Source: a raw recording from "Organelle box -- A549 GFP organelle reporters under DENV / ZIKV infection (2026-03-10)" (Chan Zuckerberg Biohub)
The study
Live A549 human lung adenocarcinoma cells, each well carrying one GFP-tagged organelle marker (NPM1, H2BC21, ACTB, SLC3A2 or G3BP1), were imaged in 3D every 6 h on a spinning-disk confocal in two uninfected wells, a Dengue-virus well and a Zika-virus well.

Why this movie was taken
It is one of 31 uninfected control fields for H2BC21 (wells A2 and B2; this one is B2), for comparison with 16 Dengue and 16 Zika fields. No virus was added here. Left: GFP-tagged H2BC21, a chromatin marker, as a maximum projection that may not span the cells' full depth, shown with gamma 0.7 and fixed contrast; the brightest parts can saturate. Right: label-free phase reconstructed from brightfield, one plane of the same field. Scale 0.353 µm per pixel. Only 4 frames, at 0, 6, 12 and 18 h after the first frame, so cells can move, divide or detach unseen between frames. Bleaching, drift and focus are uncorrected. Fields of one well may overlap and are not independent replicates. The field was not chosen for what it shows and may be uneventful.

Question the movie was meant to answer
How do the number, arrangement and shape of the cells, and the appearance of their chromatin, compare across 18 h without infection?

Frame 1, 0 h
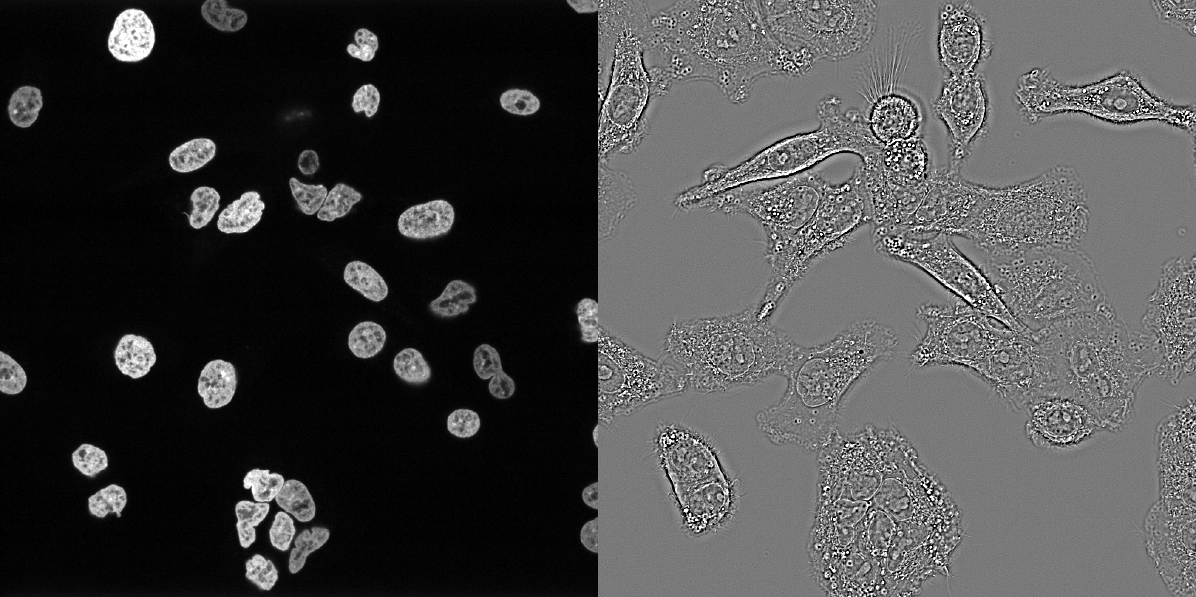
These are A549 lung adenocarcinoma cells, an epithelial line that spreads, crawls and divides on the substrate. H2BC21 is a core histone H2B wrapped into nucleosomes with DNA, so its GFP tag reports where chromatin lies and how densely it is packed; phase shows the cell bodies. Dengue and Zika viruses replicate in the cytoplasm on ER membranes, but infection could also reach chromatin more directly: in other cells Dengue capsid and NS5 enter the nucleus, and the capsid binds core histones (PMC11926096, PMC3164731). This uninfected field shows how much cell number, shape and chromatin vary without virus.

The culture is sparse, with about 36 nuclei, including those cut by the field edge, and nearly half the substrate bare, leaving room to migrate and proliferate. Most cells are in interphase: they are flat or spindle-shaped, and their chromatin is a fine mesh around dark holes, many probably nucleoli. One cell has rounded up while long retraction fibres still anchor it; the faint bar of H2BC21 inside is probably a metaphase plate, dim because it sits largely above the projected depth. The rounded, granular cell beside it has a small, dim nucleus, whose cause is unclear.

Nuclei already vary without infection, from smooth ovals to lobed or indented forms. About six crowd within one broad outline, either a tight colony or a multinucleate cell. Brightness also differs between cells, reflecting tag level, DNA content, compaction or depth.

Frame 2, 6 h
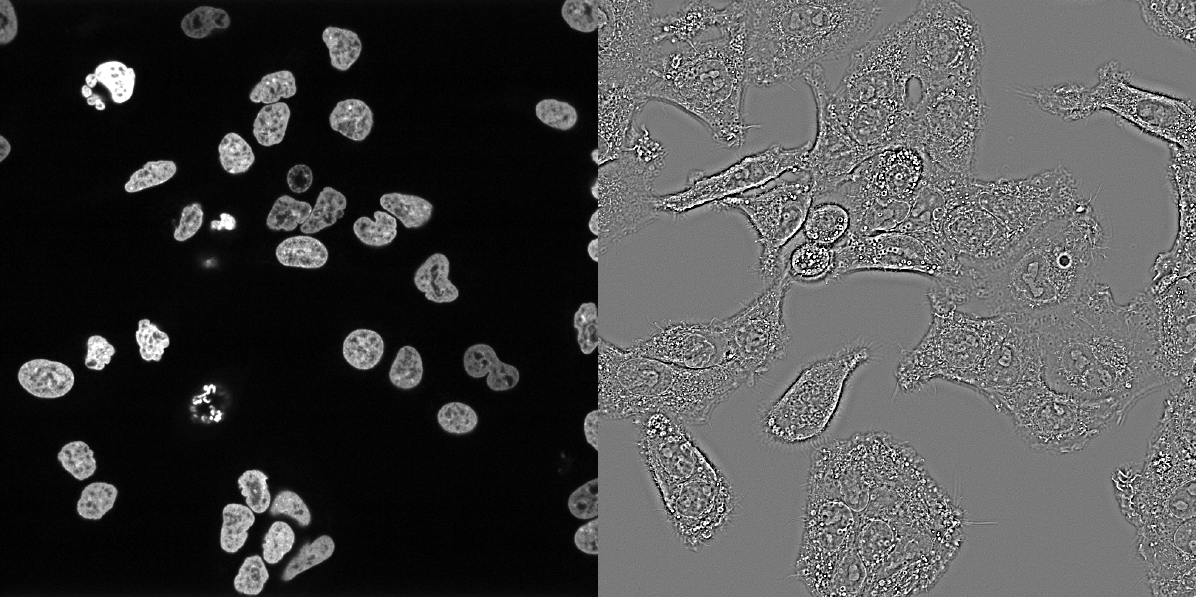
The population is dividing: cells at several mitotic stages appear within this interval. Nuclei rise from about 36 to about 47, but migration contributes, since about five more of them are now cut by the field edge. In the lower-left centre, a cell that was flat with an interphase nucleus has drawn in; its chromatin is now separate condensed threads in a ring, consistent with prometaphase. Two adjacent rounded cells, one with compact H2BC21 and one dim, probably out of depth, look like late-mitotic daughters of the bright nucleus that lay nearby. Farther left, one round nucleus has been replaced by two smaller, lobed, bright ones, probably daughters decondensing in early G1. The earlier metaphase bar is gone, and its daughters may be among the new nuclei nearby.

The large, bright nucleus at upper left is now C-shaped, its mouth closed by a chain of micronucleus-like bodies. Its area and summed H2BC21 stay close to their earlier values rather than halving, although saturation makes the sum approximate, and no sister nucleus appears beside it. Its cell remains spread, so apoptosis is unlikely. Mitotic slippage, a failed division or reshaping of the nucleus without mitosis would fit better than a completed division; none was seen happening. The small, dim nucleus persists inside its compact, granular cell, with a hollow centre, and the six-nucleus group keeps its number.

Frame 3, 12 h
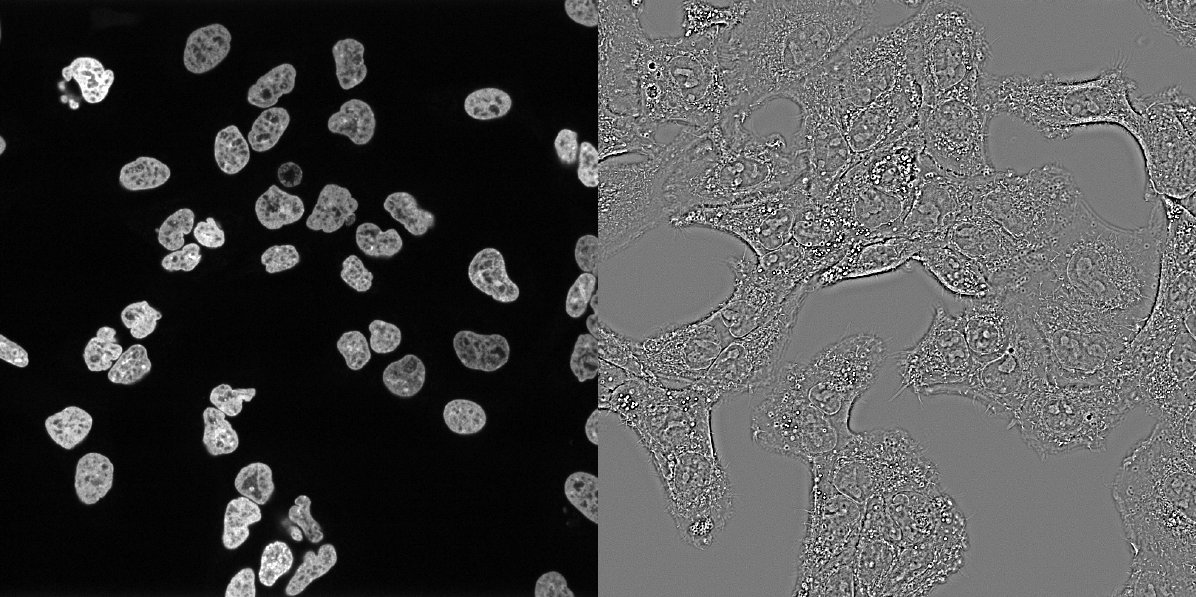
The cells that were in mitosis have exited it, and no clearly condensed mitotic figure remains. The prometaphase cell is now replaced by two adjacent, decondensed nuclei, one with a tail-like extension; its chromosomes evidently segregated, but it is unclear whether cytokinesis finished. The two rounded cells have flattened, and three interphase nuclei now sit where one flat nucleus and their compact and dim H2BC21 signals were, supporting late-mitotic daughters. At least two more divisions probably ran unseen: the large oval nucleus in a spindle cell and a round nucleus near the centre have each given way to two smaller ones.

Nuclear number rises modestly, and cells spread into closer contact, narrowing some gaps. The bright nucleus with micronucleus-like bodies persists in a spread cell, further evidence against rapid apoptosis. The six-nucleus group has not divided, but one member is now narrow and constricted beside a small chromatin body. Irregular nuclei therefore occur here without virus.

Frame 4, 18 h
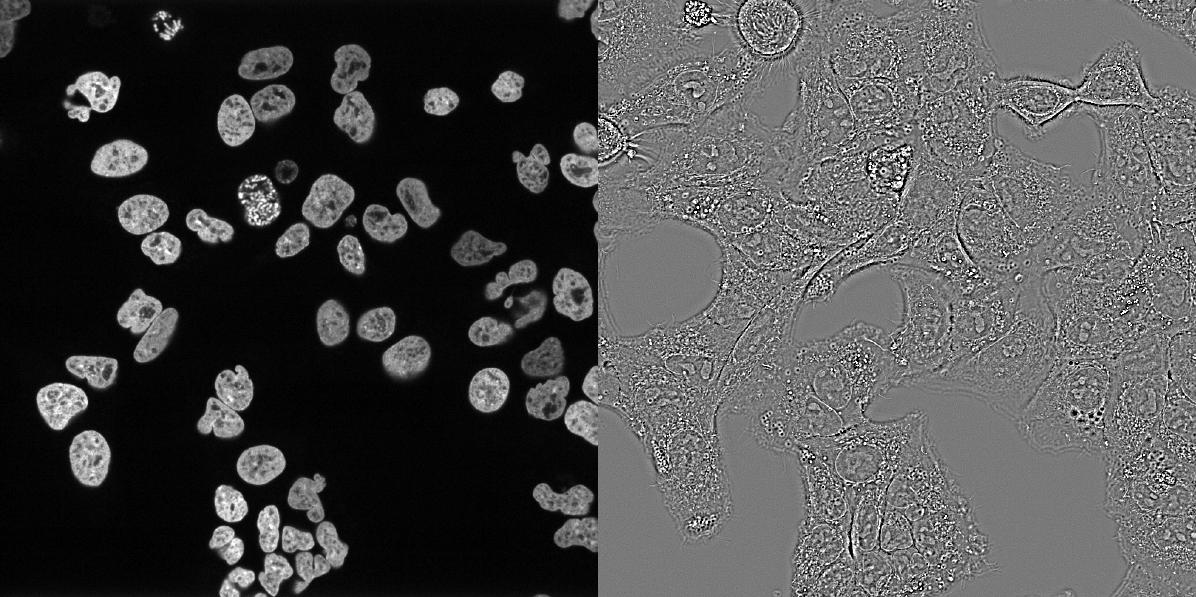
Proliferation continues, with nuclei rising from about 50 to just over 60 and cells spread into closer contact, though about a fifth of the substrate remains bare. One cell near the centre is entering mitosis: its previously mesh-like chromatin has condensed into bright, separate threads within a still nucleus-shaped outline, consistent with prophase. At the top, a cell has rounded up on retraction fibres with clumped H2BC21, probably prometaphase; another rounded cell on retraction fibres is half outside the left edge, its stage hidden. At upper right, a spindle cell's large nucleus has been replaced by two smaller ones in two cells joined by a narrow neck, probably late cytokinesis.

The crowded six-nucleus group now holds about twelve smaller, often lobed nuclei, so several probably divided within six hours, though some at the bottom may have moved in across the field edge. Dark borders in phase run between some of these nuclei, so this is a colony of several cells, even if some contain two nuclei. Related cells still roughly in step could give such clustered divisions.

Not every division looks clean. Toward the right, near where two large nuclei lay, one nucleus is now a chain of three lobes, and a thin H2BC21 thread ties it to a small chromatin body, suggesting a chromatin bridge or lagging chromosome from an unseen mitosis. Near the centre, a small chromatin body now lies free beside a nucleus that earlier carried a similar bud, probably a micronucleus. Some earlier daughter nuclei near the centre have enlarged and smoothed, consistent with G1 growth, but the prometaphase cell's pair and several others remain lobed. The micronucleated cell and small dim nucleus persist, so uninfected chromatin is varied but mostly interphase.

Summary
A549 cells crawl, spread and divide wherever substrate is free. H2BC21, built into nucleosomes, shows their chromatin as an open interphase mesh or as condensed chromosomes in mitosis. At 0 h the culture is sparse, with about 36 nuclei including those cut by the edge and one probable metaphase. By 6 h one cell has reached prometaphase, two rounded neighbours are probably late-mitotic daughters, and a bright nucleus has become C-shaped with micronucleus-like bodies. By 12 h these mitoses have ended: two decondensed nuclei sit where the prometaphase cell was, and the rounded cells have flattened. By 18 h one cell is in prophase and another is probably in prometaphase, while a pair is probably finishing cytokinesis. The six-nucleus group now holds about twelve nuclei, and one nucleus elsewhere is a chain of lobes tied by a chromatin thread to a small body. Just over 60 nuclei are present and cells touch more, though gaps remain. Division clearly contributes, but so does migration across the field edge.

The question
The movie answers it partly. Without virus, nuclear number goes from about 36 to 47, 50 and just over 60, barely rising between 6 and 12 h. Cells cover roughly 55% of the field at 0 h and almost 80% at 18 h, as separate flat or spindle-shaped cells become a more continuous, still patchy sheet. Another field of the same well also gained nuclei, from about 30 to 53 by automated count. Most chromatin stays an interphase mesh with dark, probably nucleolar, holes throughout. Condensed figures occur at 0, 6 and 18 h but are not evident at 12 h. Lobed, paired, bridged and micronucleated nuclei are present, so these shapes alone cannot indicate infection. Six-hour gaps hide most divisions and any brief deaths, and one field cannot give a proliferation rate or show how infected wells differ.

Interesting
1. The bright micronucleated nucleus persists from 6 to 18 h in a spread cell, and its area and summed H2BC21 did not halve when it changed shape. This may be slippage or failed segregation in a cell with extra DNA, or reshaping without mitosis. I am fairly confident that it survives, but not of the cause. In HeLa cells given a DNA-damaging drug, most micronuclei also persist (PMC7502055). Imaging every 5 min with a DNA dye, lamin and centromere labels would test it.

2. The small, dim, partly hollow nucleus lasts all 18 h inside a compact, very granular cell that is already rounded at 0 h and later sits among flat neighbours. The cell may be dying or engulfed, or quiescent and low-expressing. My confidence is low. Membrane and LAMP1 labels, a viability dye and z-stacks would distinguish these.

3. The crowded group goes from six to about twelve nuclei between 12 and 18 h, and many are lobed. Several divisions close together are likely, though fragmentation, overlapping nuclei or entry across the lower edge could add to the count. Phase borders show several cells, so common ancestry is a simpler explanation for synchrony than one shared cytoplasm. My confidence is moderate for division and low for the mechanism. A membrane marker, photobleaching of a freely diffusing cytosolic protein and frequent imaging would decide.

